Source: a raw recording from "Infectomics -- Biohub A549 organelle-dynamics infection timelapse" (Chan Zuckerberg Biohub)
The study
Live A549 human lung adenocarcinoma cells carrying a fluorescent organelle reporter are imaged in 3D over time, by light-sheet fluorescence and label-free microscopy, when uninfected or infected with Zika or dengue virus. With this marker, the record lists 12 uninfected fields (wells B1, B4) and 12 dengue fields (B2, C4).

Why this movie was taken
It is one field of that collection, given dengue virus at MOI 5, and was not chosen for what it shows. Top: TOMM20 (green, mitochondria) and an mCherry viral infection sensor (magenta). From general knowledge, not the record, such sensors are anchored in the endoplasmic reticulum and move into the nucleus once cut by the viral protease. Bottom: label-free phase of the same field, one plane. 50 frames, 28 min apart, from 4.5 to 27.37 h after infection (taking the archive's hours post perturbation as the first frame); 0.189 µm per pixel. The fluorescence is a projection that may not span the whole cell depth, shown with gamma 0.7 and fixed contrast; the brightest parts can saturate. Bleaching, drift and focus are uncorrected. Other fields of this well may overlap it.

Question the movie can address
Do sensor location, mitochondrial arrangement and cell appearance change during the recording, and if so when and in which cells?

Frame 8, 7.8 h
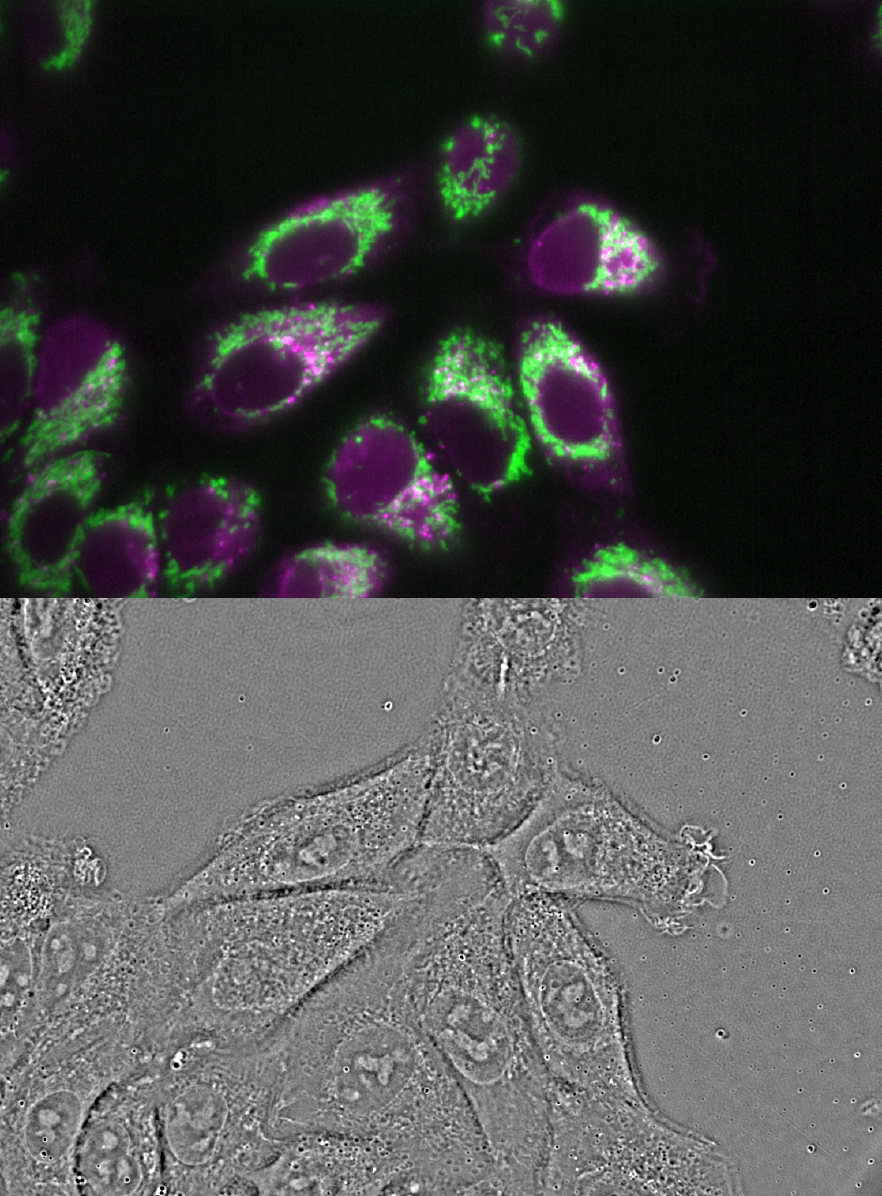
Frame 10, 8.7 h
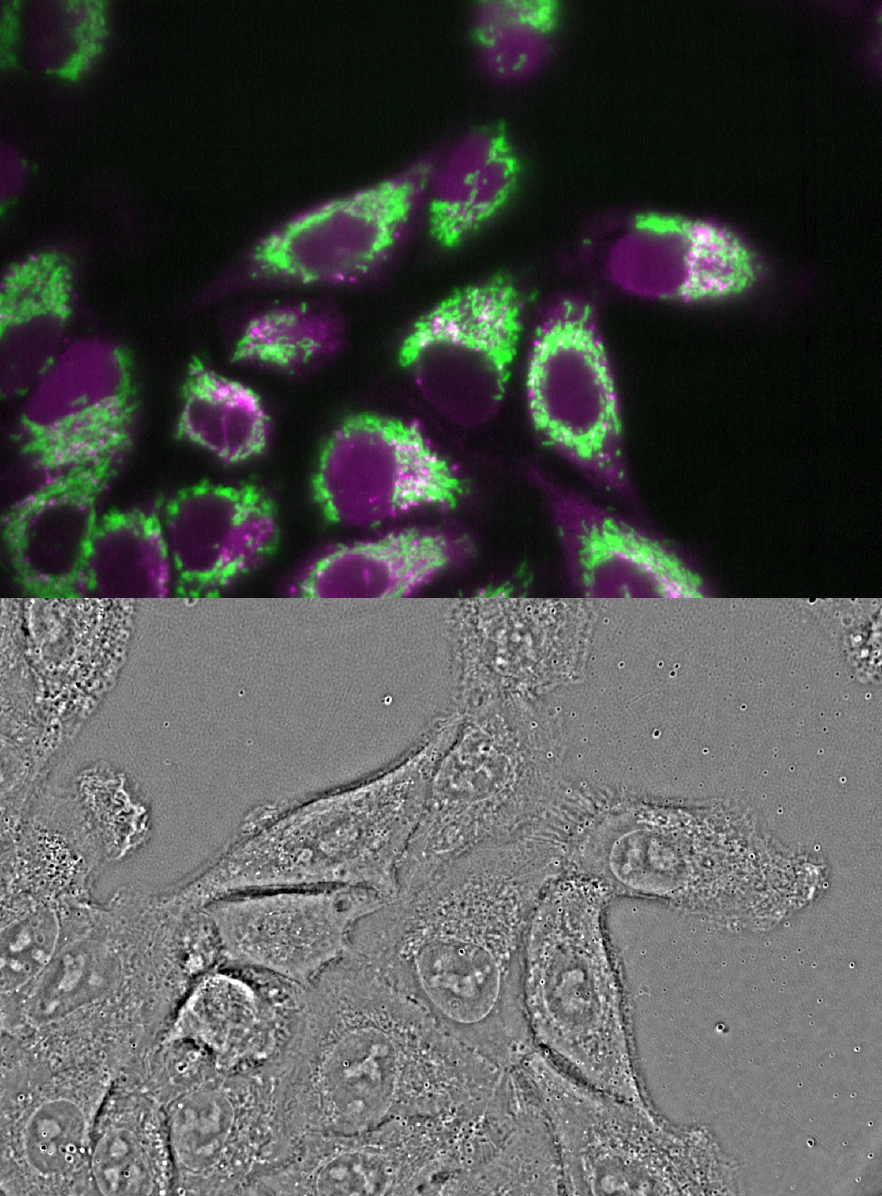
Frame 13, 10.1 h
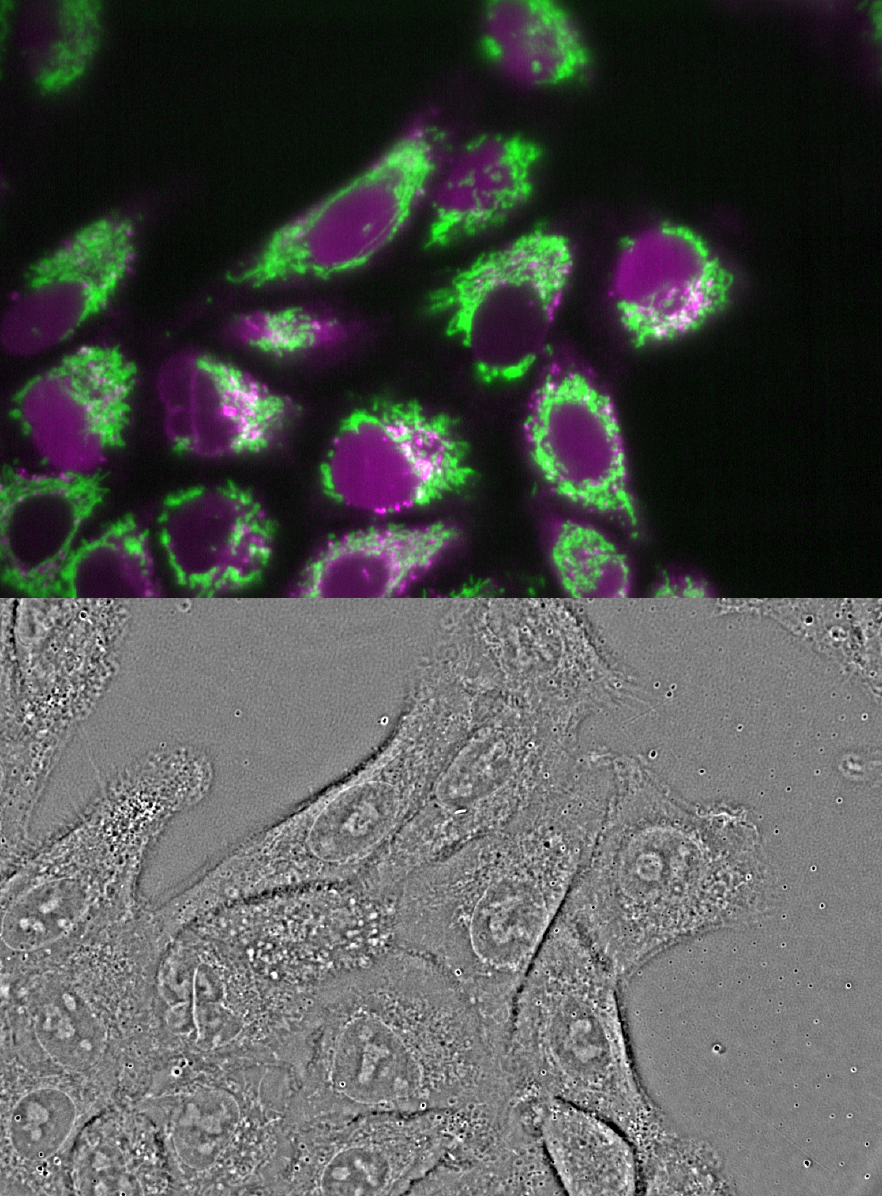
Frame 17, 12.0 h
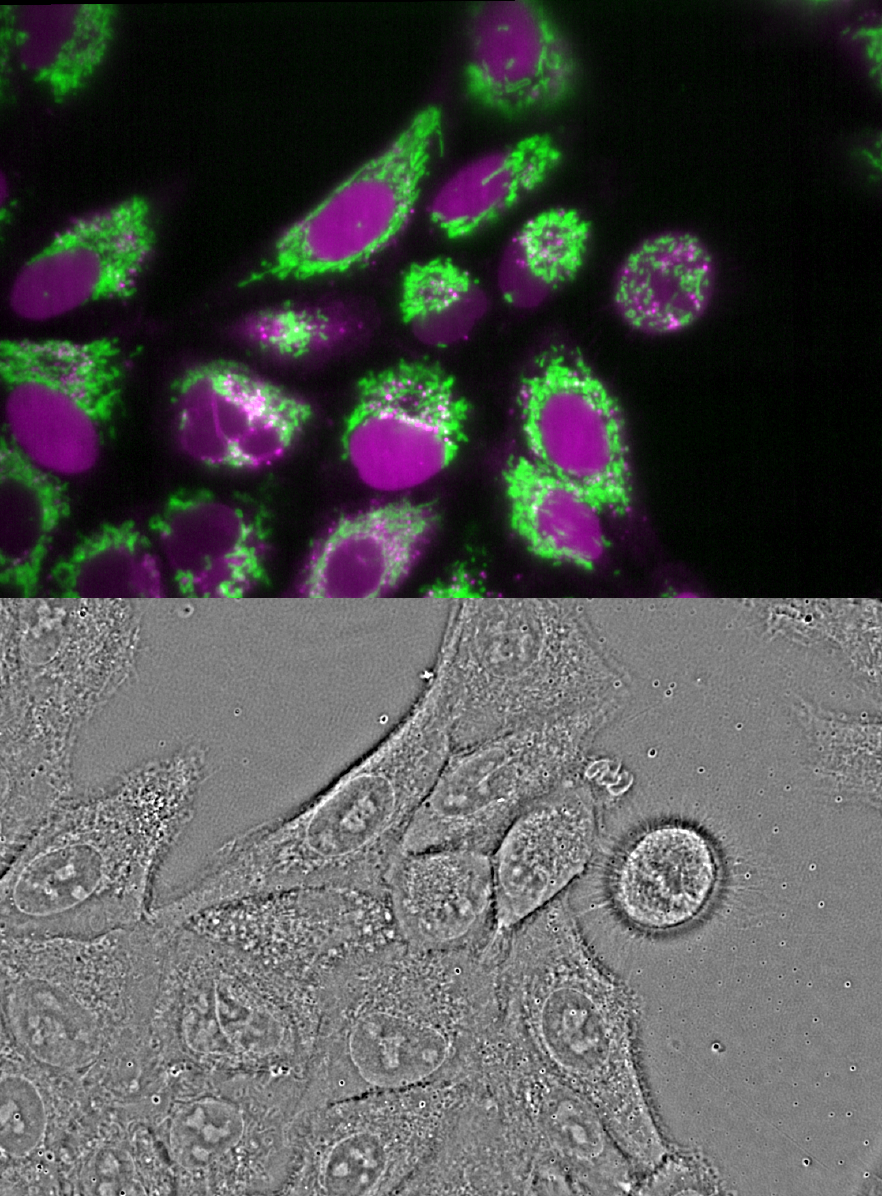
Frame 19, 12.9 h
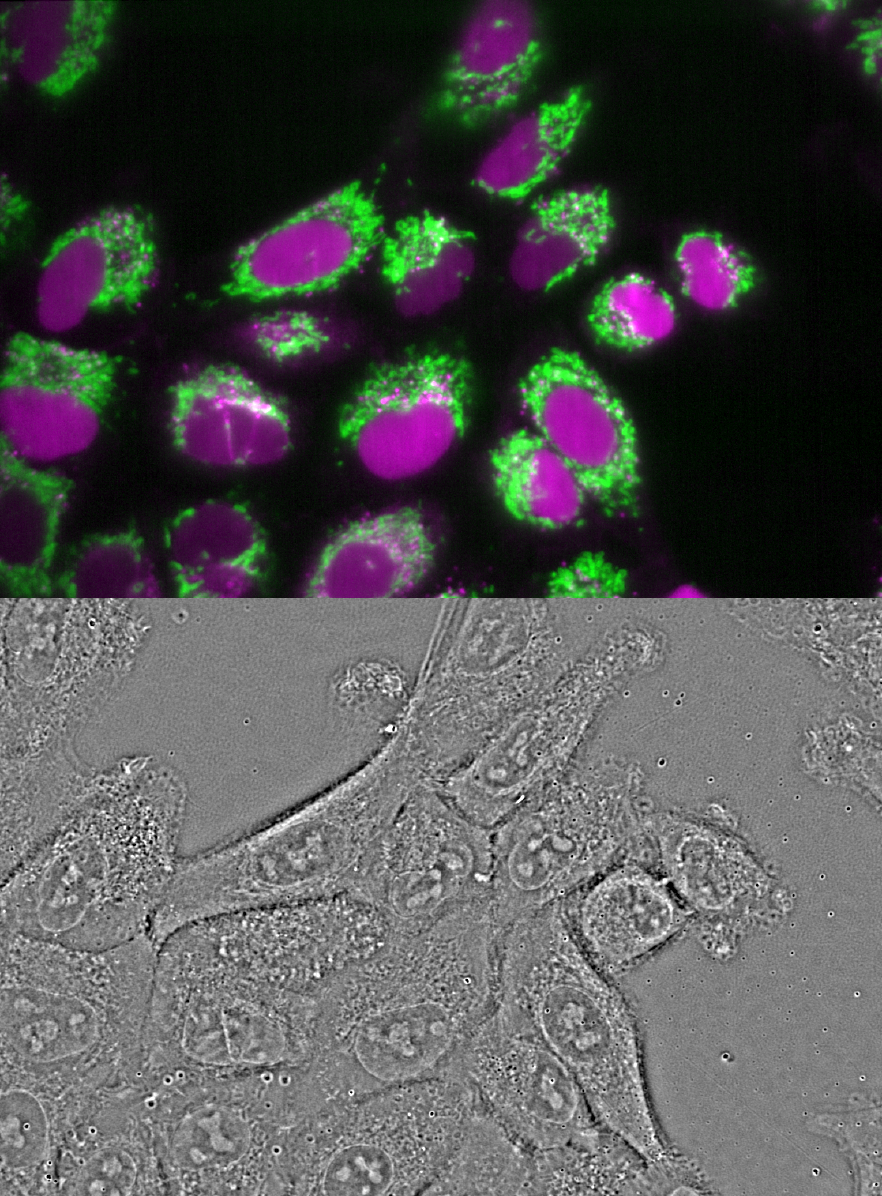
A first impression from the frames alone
A failed division leaves an apparently enucleate, long-lived cytoplast that holds released-looking mCherry, beside a sister with two nuclei. Seen: a furrow forms at 8.2 h within one or two frames of the nucleus losing its nucleoli. Both nuclear regions end up on one side. The triangular product shows no nucleus in phase or fluorescence, but keeps mitochondria, mCherry puncta and a diffuse cytoplasmic mCherry haze to 27.4 h, about 19 h later. Established: dengue replicates in the cytoplasm, and freed sensor needs a nucleus to concentrate in. Inference: the pair is a natural test of the sensor, because without a nucleus the free pool stays cytoplasmic. It could also show whether viral protease activity persists without host transcription. The haze is already present near 9.6 h, so it may partly be ER-anchored sensor.

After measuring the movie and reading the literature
A nucleus-free cell keeps its dengue sensor cytoplasmic
In one of about eight cell divisions seen, all visible nuclear material went to one daughter, and the other lived about 19 hours with no visible nucleus and kept its infection sensor spread through the cytoplasm while its sister's sensor filled the nucleus.

Three tests that this finding needs cannot be run on these data: a 3D or DNA check for a nucleus, a viral marker in the cytoplast, and the mobility of its mCherry. A texture test was run and failed its own positive control. What follows rests on one event.

In one of about eight divisions seen in this field, a cell with one nucleus at 7.3 h furrowed at 8.2 h and by 8.7 h was two cells, one holding both nuclear regions. The other divisions gave nucleated daughters, and their speed is similar. The nucleated sister ends with two nucleolated lobes of about twice the usual nuclear area, as if it kept everything. The other product shows no nuclear rim, nucleoli, mitochondria-free hole or bright mCherry body in the frames viewed to 27.4 h, yet stays spread with stable TOMM20. Infected cells here fill their nuclei with sensor, so the absence of any filling body is a second sign that none is hidden.

The pair is a natural comparison. In dengue fields cytoplasmic mCherry fell by about half as nuclei brightened; in two uninfected fields it did not. The sister's fell from about 130 to 55 units as its nucleus rose to saturation. The cytoplast's fell only from 226-333 to 164-222, and at frames 39-50 none of 12-17 nucleated cells per frame reached it, in level or per unit of TOMM20. Total mCherry did not grow. Absence of a nuclear sink and of new synthesis fits this, by inference.

'Released-looking' is not established, and several measurements lean against it. The haze was there at 8.7 h, while the mother's and sister's nuclei were dark with bright rims, so it began as mainly anchored sensor. It never rises. It was already about twofold above the field at birth. Late, its haze/TOMM20 ratio (0.51-0.65) is close to that of uninfected cytoplasm (0.45-0.57), as uncut sensor would give.

The projection could hide a small micronucleus and mixes thickness with concentration; gamma was removed, but saturation clips the sister's rise. Frame sampling at 28 min hides the chromosome movements, so the cause of the misdivision is unseen, and one event cannot implicate dengue.

The archive has no paper. The nearest work opened, an ER-anchored dengue reporter in U2OS cells (PMC9640912), reports nuclear filling from about 8 h, half-maximal near 14 h, and none in mock. What is left as new is the single matched pair with and without a nucleus. Living cytoplasts and binucleation are known. Staining for NS3 or dsRNA, photobleaching, or the 3D stack would settle the open part.

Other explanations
1. Haze is mainly uncut ER-anchored sensor because the cytoplast has little viral protease, about 50%. For: present at 8.7 h while the mother's and sister's nuclei were dark with bright rims; late ratio 0.51-0.65 is close to uninfected 0.45-0.57. Against: the sister is positive. Not excluded.
2. Hidden nucleus or micronucleus outside the projection, about 8%. Against: no rim, nucleoli or filling body for about 19 h, and doubled nuclear area in the sister. A tiny or ruptured micronucleus is not excluded.
3. Unrelated neighbour slid over the division, about 3%. Against: the two halves of the frame 9 dumbbell become the two products.
4. Haze level reflects thickness or glare. Part of the absolute excess may: it was already twofold at birth. Against as full explanation: the excess survives division by TOMM20, the haze ends at the cell edge, and it predates neighbour brightening. About 10% for the later divergence.
5. Dengue caused the failed division: 1 event, no rate in controls, cannot tell; sporadic error in a cancer line is as good.

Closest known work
PMC9640912 (opened), the nearest: FlavER, an ER-anchored NLS reporter cut by dengue protease. Same: nuclear filling in infected cells from about 8 h, half-maximal about 14 h, none in mock. Differs: different reporter, U2OS cells; no anucleate cell in the passages read. Left as new: a single matched pair with and without a nucleus.
PMC5438690 (opened): failed cytokinesis in spheroids gives binucleate cells. Same: binucleation from a mis-oriented division. Differs: daughters stay joined, no anucleate product in the passages read.
PMC12341899 (abstract only): enucleated cells still migrate; deliberately made, uninfected.
PMC7500557 (abstract only): mechanics of mass-enucleated cytoplasts; no virus.
PMC5225315 (abstract only): flaviviruses repress host translation while viral synthesis continues; nucleated cells.

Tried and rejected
Measurements against the 'released' reading: haze present at birth; no rise in haze or total mCherry; a fall of about 30%; late haze/TOMM20 equal to or slightly above uninfected cytoplasm.
Measurement against a pure contrast reading: the cytoplast was already about twofold above the field at frame 10, so the absolute 4-fold late excess overstates the divergence.
Texture: CV 0.078 early and 0.054-0.060 later in the cytoplast, 0.044-0.068 in mitotic free pool, 0.055-0.063 in uninfected fields. It cannot separate the known cases, so 'reticular and unchanged' is undecidable here.
Watershed totals for the sister failed at frames 13-28 and 42; a fixed circle replaced them but misses part of the cell at frames 24-33. Sister cytoplasm has few pixels at frames 12-22.
Searches on flavivirus in enucleated cells gave no direct hit, weak evidence because older literature is poorly covered.

